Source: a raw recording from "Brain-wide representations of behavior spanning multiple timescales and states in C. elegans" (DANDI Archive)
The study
The authors image calcium in neurons across the head of freely crawling adult C. elegans while measuring locomotion and feeding with a separate camera. They ask how neurons represent behaviour, over which timescales, and how this depends on the animal's state. The collection has 38 worms; some received one brief heat pulse halfway through.

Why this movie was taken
It is one of the heat-pulse recordings, not chosen for what it shows. Young adult, NeuroPAL strain SWF702; a stage tracks the head. Spots are neuronal nuclei, not identified here. Left: GCaMP (brighter with calcium) as recorded. Top right: GCaMP centred and rotated to hold the head roughly still. Bottom right: calcium-insensitive red nuclear markers, aligned alike; changes shared with this panel are motion or focus. Maximum projection over depth, so nuclei overlap; lightly smoothed; fast movement smears nuclei; contrast fixed per channel; bleaching uncorrected. 100 volumes, 0.6 s apart, 0 to 59.55 s, from a recording of about 16 min. Pixels 0.36 µm. An infrared laser warms the worm by about 10 °C for 1 s at about 16 s (near frame 27); the warming is gone within 3 s.

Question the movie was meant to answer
Does GCaMP signal in head nuclei, or the animal's movement, change around the heat pulse, and if so where, when and for how long?

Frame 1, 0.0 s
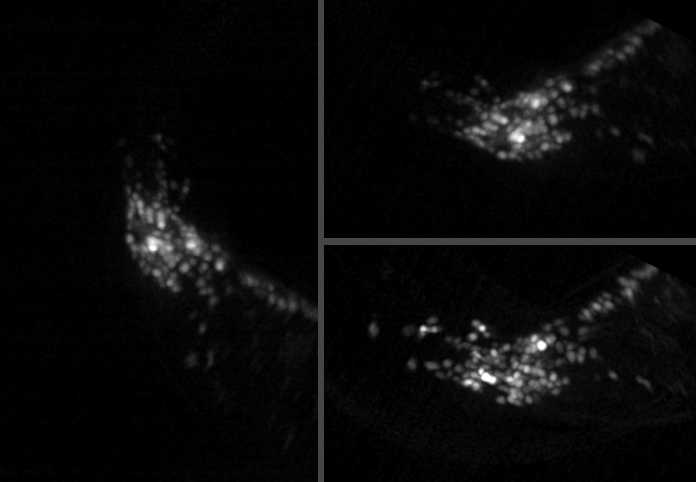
The worm's head ganglia hold most of its brain: roughly 150 or more neurons packed around the nerve ring, the neuropil in which they synapse. Sensory neurons feed interneurons there, which drive head and body motor neurons and so set forward crawling, reversals and turns. GCaMP in the nuclei follows the calcium that accompanies depolarisation, with a lag of around a second. The sparse nuclei at one end probably lie toward the nose, the dense mass is the ganglia near the ring, and the single file leaving it is probably the ventral nerve cord with its motor neurons.

The experiment will warm the animal abruptly. In other work, noxious heat excites sensory neurons such as AFD and FLP and triggers withdrawal (PMC3308950); here the test is which nuclei respond and whether the effect outlasts the heat.

About 16 s before the pulse, the animal is already backing up according to the behaviour camera, with its head flexed toward the cord side. GCaMP is uneven: a mid-ganglion group is brightest without being the brightest in the red marker, so it may be active, perhaps as part of the reversal circuit, but differing expression could also explain this. Only changes over time will separate the two.

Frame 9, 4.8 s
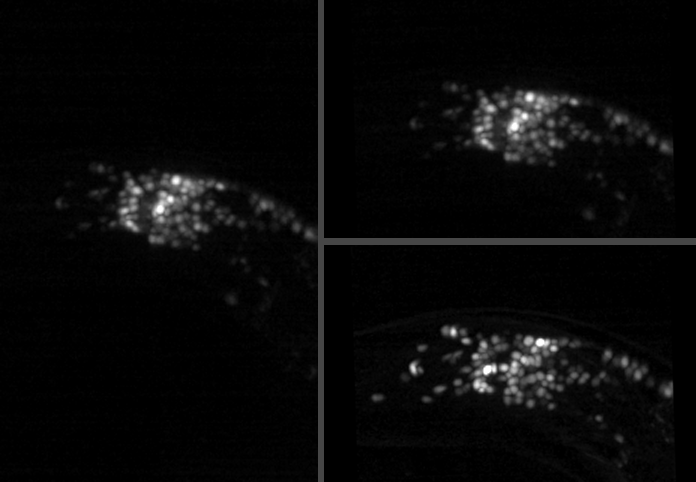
Before any heat, the worm ends a short reversal and starts forward while it reverses its head bend, probably by contracting muscle on one side of the neck as the other relaxes. The behaviour camera has it backing up until 2.4 s and moving forward afterward. The head starts flexed toward the presumed ventral cord, straightens within about 2 s, and by 4.8 s the cord side is the outer, convex edge, so this is a ventral-to-dorsal swing. In other work, head motor neurons such as SMD and RMD drive such bends. The nuclei nearest the nose smear in several frames, suggesting continued small nose movements.

With the head straighter, a nucleus-poor band separates the anterior nuclei from the main mass, probably the nerve ring neuropil. One nucleus at the anterior end of the mid-ganglion row dominates GCaMP, about four times the typical nucleus during the reversal, and slips only slightly, to about 3.6 times, after it ends; the red marker there is steady. High activity during backing is therefore plausible, but so far strong expression could look the same. Reversal and head bending are both part of the pre-heat baseline.

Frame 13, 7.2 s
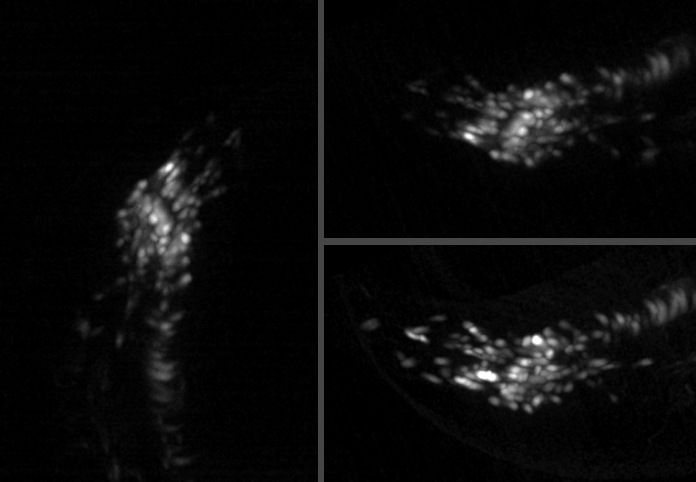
Still about 9 s before the heat, the worm, now crawling forward, makes a large, fast turn toward the presumed ventral side. The nose flexes first, already curling toward the cord side at 5.4 s while the neck is nearly straight. By 6.0 s the neck has followed, putting the cord on the inner edge of the bend. Head and cord then swing round together, so by 7.2 s the head has turned well over 90° in about 2 s.

This nose-first order fits the forward movement the behaviour camera records and suggests a head-led steering bend, probably driven by ventral neck muscle under head motor neurons such as SMD and RIV. At 7.2 s head nuclei streak along the head's axis while cord nuclei streak sideways, so the head is sliding lengthwise as the neck sweeps.

Two GCaMP signals now move in opposite directions. The anterior mid-ganglion nucleus, so bright during the earlier reversal, is dimming. A small dorsal group in front of the nerve ring brightens, without a matching rise in the red marker, and may belong to forward or ventral-bend circuitry. A strong turn after the pulse will not by itself show a heat response.

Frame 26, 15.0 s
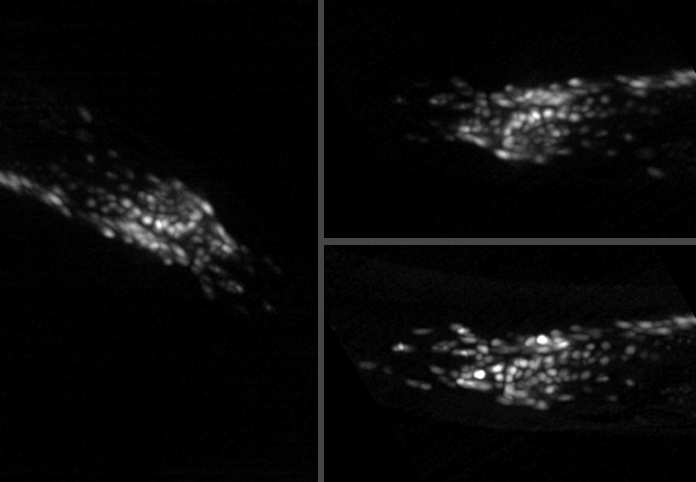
The worm crawls forward steadily while its head bends rhythmically: after the ventral flexion of 7.2-9.6 s, the cord side becomes convex at 10.8-12.6 s, a dorsal bend. By 13.8 s the cord side is sharply concave again. Ventral bends thus recur about every 6-7 s, so the earlier turn looks like a large half-cycle of undulation.

At 13.8 s the head has already swung ventrally while the cord nuclei streak sideways; by 15.0 s the neck has followed and is nearly straight. This head-first order fits a wave travelling backward along the body, as in forward crawling, and the behaviour camera confirms it, with speed reaching about 0.1 mm/s. The animal is also feeding, at about one pharyngeal pump per second.

Through this forward run the anterior mid-ganglion nucleus keeps losing GCaMP, from about 3.4 to 2.6 times the typical nucleus, across both dorsal and ventral bends and without a matching loss in red. Its brightness is therefore calcium activity rather than expression alone, high during the earlier reversal and low in forward crawling, as expected of a reversal neuron. With the pulse about 1 s away, another dorsal swing would be expected near 17-19 s even without heat.

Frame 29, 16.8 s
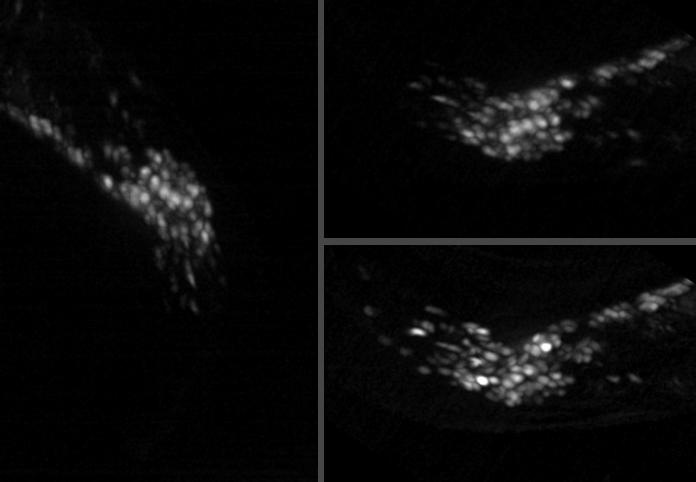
As the heat arrives, the worm breaks off a brief, nearly straight pose and flexes its head toward the presumed ventral side. Posture barely changes from 15.0 to 15.6 s. By 16.2 s the cord side is concave, and it is more so at 16.8 s. The ganglia do not shorten measurably: bright red nuclei in front of and behind the ring stay 25-26 µm apart. The nucleus-poor nerve ring band, clear at 15.6 s, nevertheless closes by 16.8 s in both channels, so the head has probably bent or rolled enough for nuclei at different depths to overlap.

The flexion coincides with the pulse, and renewed ventral bending after straightening departs from the dorsal swing I expected next. It could be the first step of a heat-evoked withdrawal, but ordinary steering could look the same, and the behaviour camera does not yet score a reversal.

No nucleus shows a GCaMP rise separable from movement; the reversal-linked mid-ganglion nucleus is still near its forward-crawling low. With about a second of reporter lag, that does not exclude activation of thermosensory neurons.

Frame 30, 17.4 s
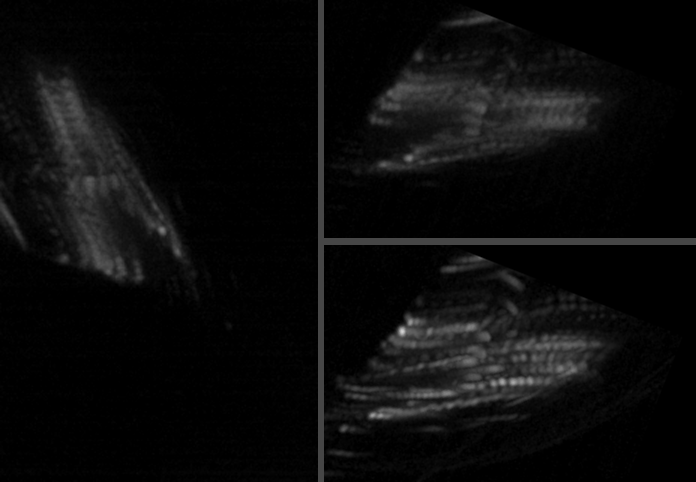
Just over a second after the heat began, the worm throws itself into a reversal. Nearly all head nuclei are drawn into long, roughly parallel streaks spanning many nuclear diameters, mostly close to the head and neck axis, the strongest smearing so far. At 7.2 s, by contrast, the head slid while the neck swept sideways, so this looks more like the whole front of the animal being carried along its length than another head bend.

The streaks do not show which way the worm moved, and stage correction may lengthen them, but the behaviour camera dates the start of backward crawling to this moment. Backing up within about 1.5 s of warming fits heat-evoked escape, following the ventral flexion at 16.2-16.8 s. In other work, heat-sensitive neurons such as AFD and FLP mediate such withdrawal (PMC3308950), and command interneurons including AVA drive backward crawling through motor neurons in the cord. Since this animal was also reversing before the heat, one event cannot exclude coincidence.

GCaMP looks dimmer, but the red nuclei smear too, so no calcium change can be read here.

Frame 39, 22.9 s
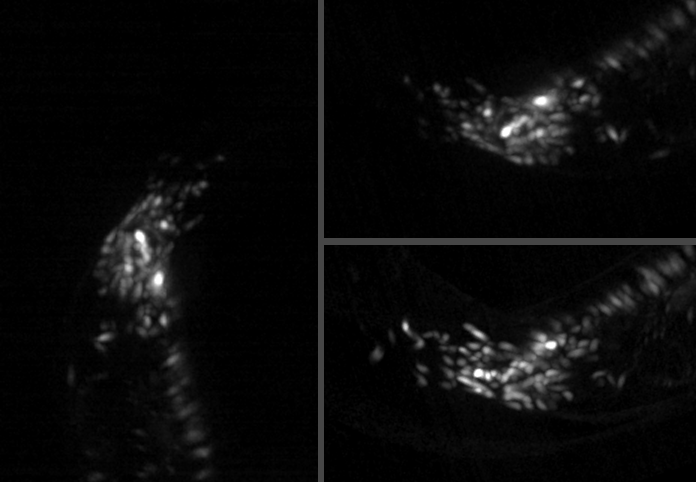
The worm backs up continuously after the heat, and its reversal-linked neurons switch on. The behaviour camera scores reversal throughout, at about 0.12 mm/s from 18 to 21 s, faster than any forward crawling before the pulse, and pharyngeal pumping nearly stops. The head keeps bending as the body retreats: strongly ventral at 18.0 s, dorsal by 19.2 s, nearly straight from about 20.5 to 21.7 s, then sharply ventral again at 22.9 s.

The anterior end of the mid-ganglion row regains GCaMP from about 18-19 s, a second or two into the reversal, and by 22.9 s reaches about five times the typical nucleus, against 2.6 before the pulse. One nucleus on the ventral edge of the ganglia roughly doubles in the same way. Neither rise appears in the red marker, and the ventral bend at 18.0 s showed much less, so bending does not explain them. The mid-ganglion nucleus was also bright in the reversal at the start of the movie, so it probably belongs to premotor circuitry for backing up, with AVA a guess, rather than sensing heat directly. The dorsal group ahead of the ring dims to its lowest level, the opposite pattern.

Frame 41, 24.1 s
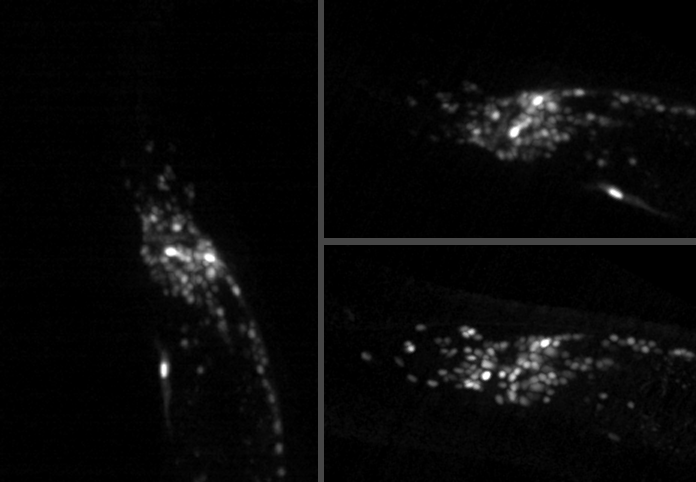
A single cell behind the head ganglia, on the presumed dorsal side, undergoes an abrupt calcium rise while the worm is still backing up. It is only a faint streak at 22.9 s, is intensely bright in GCaMP by 23.5 s, and remains so at 24.1 s. Its red signal stays very weak, so refocusing alone is unlikely to explain this. The signal fills a spindle-shaped body and tapering process along the body axis, unlike the round neuronal nuclei. This may be the non-neuronal head mesodermal cell, which sends processes forward and back through the neck and in other work fires about every 50 s with the defecation cycle, helping contract neck muscle (PMC10349088), but its identity is a guess. Starting about 7 s after heat onset, the rise is too late to suggest direct heating.

Meanwhile the neck straightens and the cord side becomes convex, continuing the alternating bends during the reversal. The anterior mid-ganglion and ventral-edge nuclei stay bright through this change of bend and in sharp focus, so bending did not create their signal. The ventral-edge nucleus is strong in the red marker too, but its red level has not risen with its GCaMP, so its calcium rise is real.

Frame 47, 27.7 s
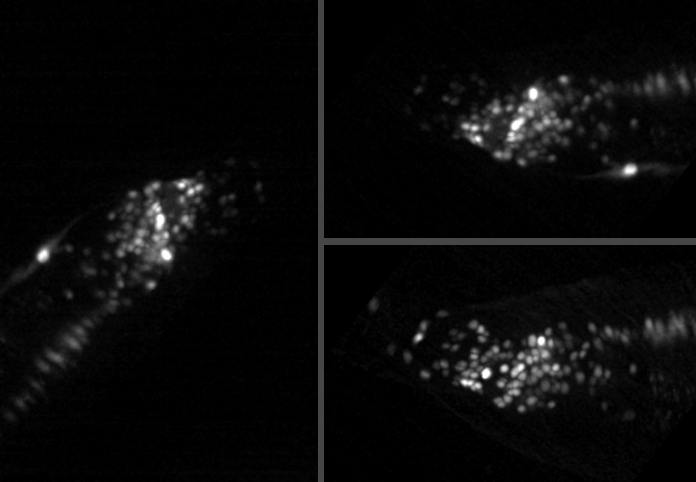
The worm's long reversal ends and it starts forward again, about 10 s after the heat. The neck bends dorsally until 25.9-26.5 s, with the cord sharply convex, while the animal is still slowly backing; the behaviour camera dates the end of the reversal to 26.5 s, about 9 s after it began. The neck straightens by 27.1 s, and at 27.7 s the nose already tips toward the cord side while the cord nuclei smear sideways. This nose-first order again fits a wave travelling backward, as in forward crawling, now confirmed by the recorded direction.

The spindle-shaped cell stays visible for over 4 s and turns with the neck, as a cell anchored along the body would. It dims by about a third at 26.5-27.1 s and is bright again at 27.7 s, which may be a change of depth. Processes now extend from both ends, and its red signal remains weak; the head mesodermal cell remains a guess.

The mid-ganglion and ventral-edge nuclei stay bright, outlasting the reversal by at least a second. The dorsal group in front of the nerve ring, dim during backing, brightens by 27.7 s without a matching rise in red, consistent with activity that accompanies the return to forward movement or the new ventral bend.

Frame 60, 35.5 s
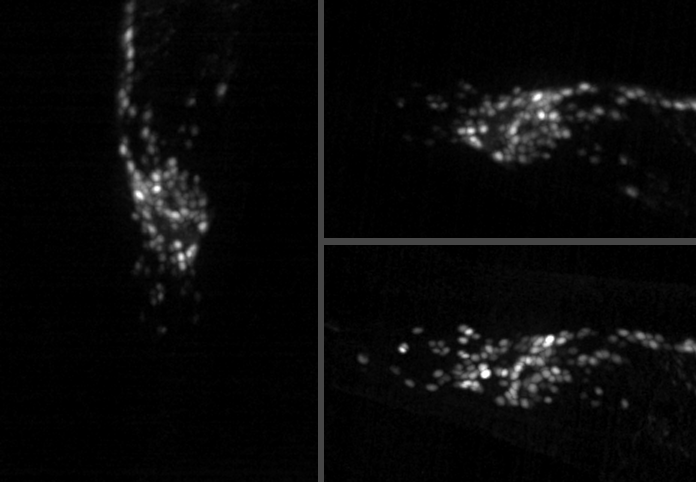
Having finished its reversal, the worm makes a deep ventral turn while moving forward, and its raised calcium signals subside at different rates. Between 27.7 and 31.3 s the head swings through roughly 200° toward the cord side, with the cord concave and smearing sideways. This resembles the ventral omega turns that often follow reversals in other work, and here it begins about a second after backing stops. The neck straightens by 31.3 s, then bends dorsally at 33-34 s with the cord in sharp focus; the animal keeps crawling forward at about 0.08 mm/s, so the sharpness reflects good stage tracking, not a stop.

The spindle-shaped cell stays bright until about 30.1 s, dims by 31.3 s and is faint afterward: a transient of about 7 s. The anterior mid-ganglion nucleus declines through the turn and is near its pre-heat level by 32-35 s, several seconds after the reversal, as slow reporter decay would allow. The ventral-edge nucleus falls only partway, remaining among the brightest at 35.5 s. The dorsal group ahead of the ring stays bright throughout. These opposite patterns follow the change from backing to forward movement better than they follow the heat.

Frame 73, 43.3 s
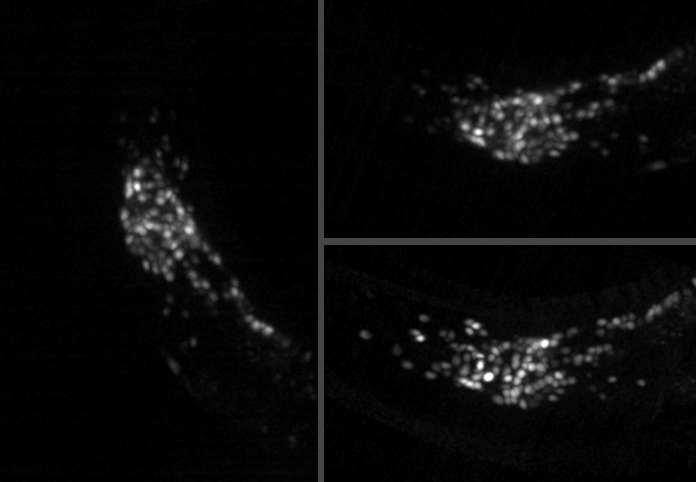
The worm makes a short reversal and then another large ventral turn, now more than 20 s after the heat. After a brief ventral bend at 36.7 s, the behaviour camera scores backward crawling from 37.3 to 39.7 s; meanwhile the neck straightens and becomes strongly bent dorsally by 39.7 s. The cord side is concave again by 40.9 s, and by 43.3 s the head has turned well over 90° ventrally, during renewed forward movement. At 42.1 s the nose curls ventrally while cord nuclei smear sideways. A ventral turn thus again follows a reversal.

At 39.7 s, as this reversal ends, nuclei streak lengthwise along the bent neck; such streaks show fast sliding, not its direction.

The anterior mid-ganglion nucleus rises modestly, from about 580 to 760 units between 36.7 and 39.7 s, and falls back to 600 by 43.3 s, so a weak, slow reversal recruits it only briefly. The spindle-shaped cell stays dim, so neither reversing nor turning alone triggers its transient. The dorsal group ahead of the ring dips during the reversal and brightens again as the ventral turn begins, while its red marker is steady, repeating the pattern after the longer reversal.

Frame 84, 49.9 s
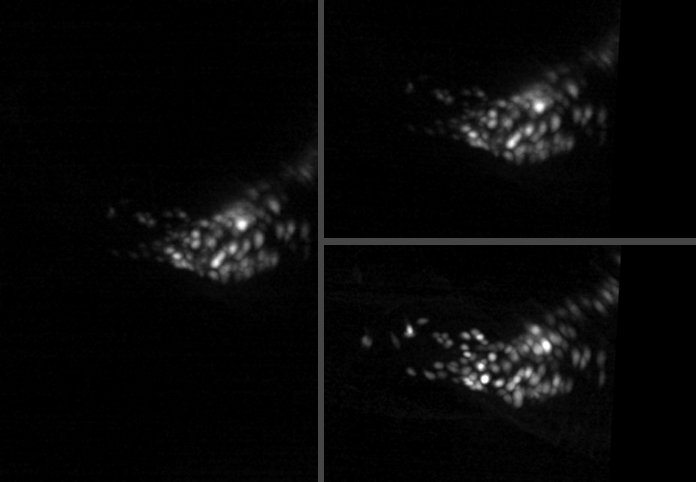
The worm completes another dorsal swing, then backs up. The cord side straightens by 44.5-45.7 s, becomes convex at 46.9 s, when the behaviour camera first scores reversal, and is concave again by 48.7 s. Between 48.7 and 49.9 s the nose swings about 80° toward the dorsal side, although the neck behind is increasingly bent ventrally. Forward travel along that bend should carry the nose ventrally. Here the head instead takes on the direction the cord had, as the body pulls it backward at about 0.1 mm/s. A reversal starting 30 s after the heat is more likely spontaneous than evoked.

The anterior mid-ganglion nucleus stays at its lowest level until about 48 s, then climbs by half within 2 s, and the ventral-edge nucleus brightens alongside it. The red marker does not follow, so both rises look like calcium. They begin a second or two after backing starts, much as the rises did after the heat, consistent with reversal circuitry rather than a heat-specific response. The spindle-shaped cell stays dim while visible.

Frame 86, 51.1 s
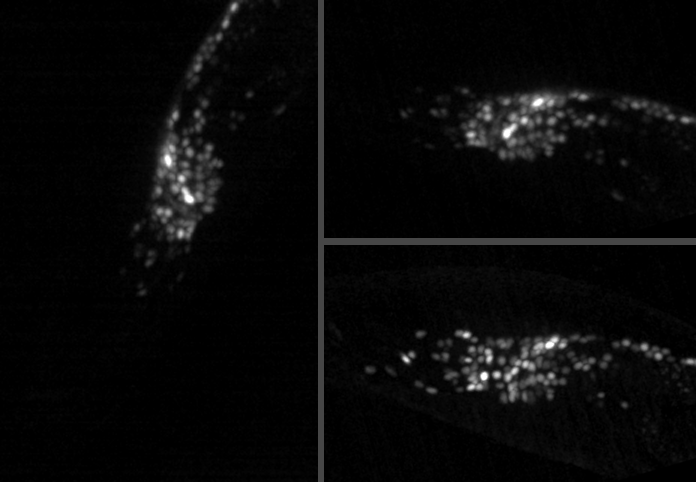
The worm continues backing up as its neck changes from a ventral to a dorsal bend. Between 49.9 and 51.1 s the nose swings roughly another 60-70° dorsally, while the cord changes from the concave to the convex edge. The head again comes close to the direction the cord held just before, as expected when the body pulls it back along its path; the behaviour camera scores reversal throughout.

The anterior mid-ganglion nucleus keeps brightening in GCaMP and is near the top of the display range in the sharply focused frame at 51.1 s, and the ventral-edge nucleus stays bright through the same change of bend. Neither gain is matched in the red marker, so renewed calcium activity is convincing at both sites. Recurrence about 35 s after heating, again during backing, favours reversal-related premotor activity over heat sensing; in other work AVA is active during backward locomotion (PMC8439659), though naming these nuclei AVA-type is a guess. The spindle-shaped cell stays faint.

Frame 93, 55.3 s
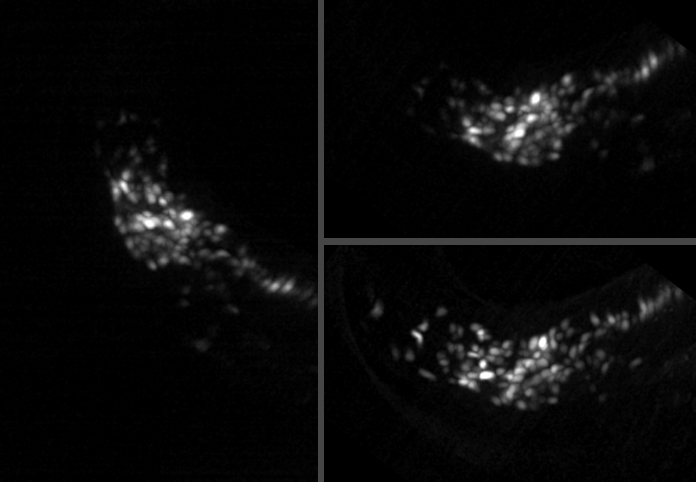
The worm finishes backing up, then bends into another ventral turn. At 51.7 s the neck is still dorsally bent, with the cord nuclei smearing, and by 52.3 s the head has taken on the direction the neck behind it held, again as if pulled along the body's path. The reversal ends at 53.0 s by the behaviour camera. After a nearly straight pose at 52.9 s, the cord side turns concave by 54.1 s, eases at 54.7 s as nuclei stretch lengthwise, and deepens by 55.3 s. The head rotates roughly 130-140° ventrally overall, while the animal starts slowly forward. As after the earlier reversals, backing gives way to a ventral turn, in other work probably driven by neurons such as RIV and SMD.

The anterior mid-ganglion nucleus peaks at about 4.2 times the typical nucleus and stays bright into the turn, outlasting the reversal by a couple of seconds, before starting to slip. The ventral-edge nucleus follows similarly. The dorsal group ahead of the ring, dim while backing, brightens from 52.9 s as reversal ends, with its red marker rising less. The spindle-shaped cell remains faint.

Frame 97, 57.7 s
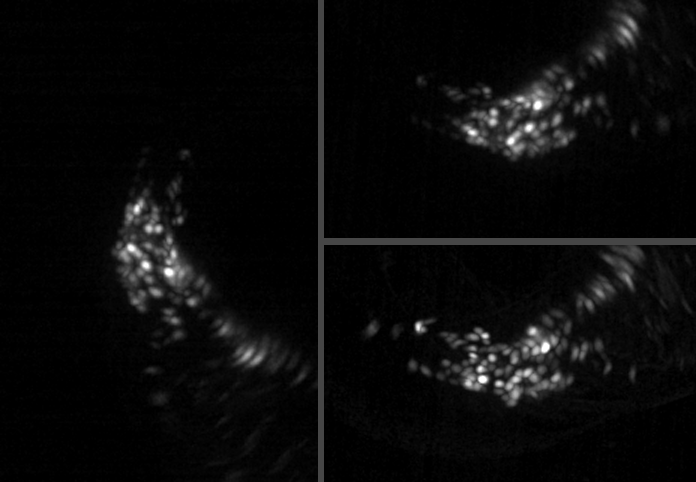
The worm finishes its ventral turn, holds still, then begins backing up. From 55.3 to 56.5 s the nose continues ventrally, with head nuclei streaking lengthwise at 55.9 s. The neck then lies close to the direction the head had held, as expected for an animal that has resumed forward crawling, and the recorded velocity is slightly positive here. Posture hardly changes from 56.5 to 57.1 s, a brief hold between directions. By 57.7 s the cord is sweeping sideways, the nose has swung roughly 25-30° dorsally, and the neck has taken on the slant of the cord farther back, the same geometry as at 49.9 s; the behaviour camera starts a new reversal at this moment.

The anterior mid-ganglion nucleus has slipped by about a fifth relative to its neighbours since the last reversal but is still well above its forward-crawling low, so its calcium fades over several seconds rather than stopping with the movement. Two neighbouring ventral cord nuclei, probably motor neurons, also stand out in GCaMP more than in red, but steadily, so tonic activity or expression could explain them. The spindle-shaped cell stays faint.

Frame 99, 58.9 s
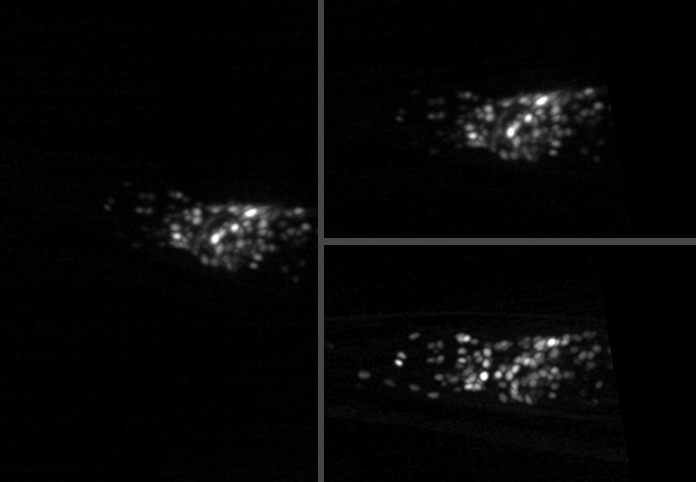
The worm straightens out of its ventral bend as it backs up. The nose swings about 80-90° dorsally in 1.2 s, but it does not lead. At 58.3 s the head is still curved ventrally relative to a neck that has already turned, and by 58.9 s the head lies close to the direction that neck held. A new dorsal head swing should begin at the nose, so this order fits the body pulling the head back along its path, in agreement with the reversal the behaviour camera scores.

The anterior mid-ganglion nucleus, which had slipped during the turn and hold, brightens again and is sharp at 58.9 s, without a matching gain in red. Renewed backing thus restores its signal, as expected of a premotor neuron for reversal; its residual brightness in between may be slow decay of calcium or reporter. The ventral-edge nucleus is again bright in both channels. The dorsal group ahead of the ring dims. The bright cord pair and spindle-shaped cell are no longer visible at 58.9 s, with the body behind the ganglia out of view, so their calcium cannot be judged.

More than 40 s after the heat, this reversal is probably spontaneous.

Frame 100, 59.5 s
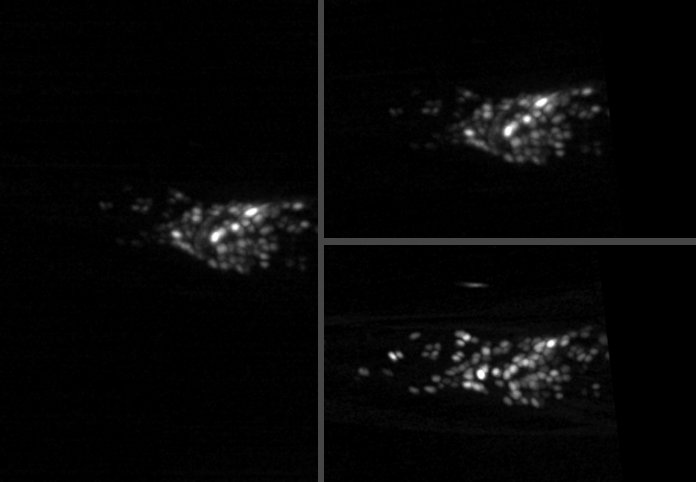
The worm's dorsal swing nearly stops. Its head turns only a few degrees after the 80-90° of the previous 1.2 s, and the nuclei stay mostly sharp. This is not evidence of a pause: the stage follows the head, and the behaviour camera still scores reversal, so the animal is probably backing with a straight neck. Near the nose, the more dorsal nuclei shift toward the ventral ones, while the presumed ventral edge of the ganglia hardly moves. A slight roll or local twist of the nose is likely, since the red nuclei rearrange alike.

The anterior mid-ganglion nuclei remain bright in GCaMP, as in the earlier reversals.

Over the minute, the best candidate for a heat-evoked response is the reversal that starts at 17.4 s, just over a second after warming, and lasts about 9 s, together with the stop in feeding. The mid-ganglion rise from about 18 s, shared by the ventral-edge nucleus, accompanies that reversal but recurs in the later one near 50 s and was already high in the one at 0-2.4 s, so it follows backing rather than heat itself. The spindle-shaped cell's transient at 23-30 s occurs once and cannot be assigned to the heat.

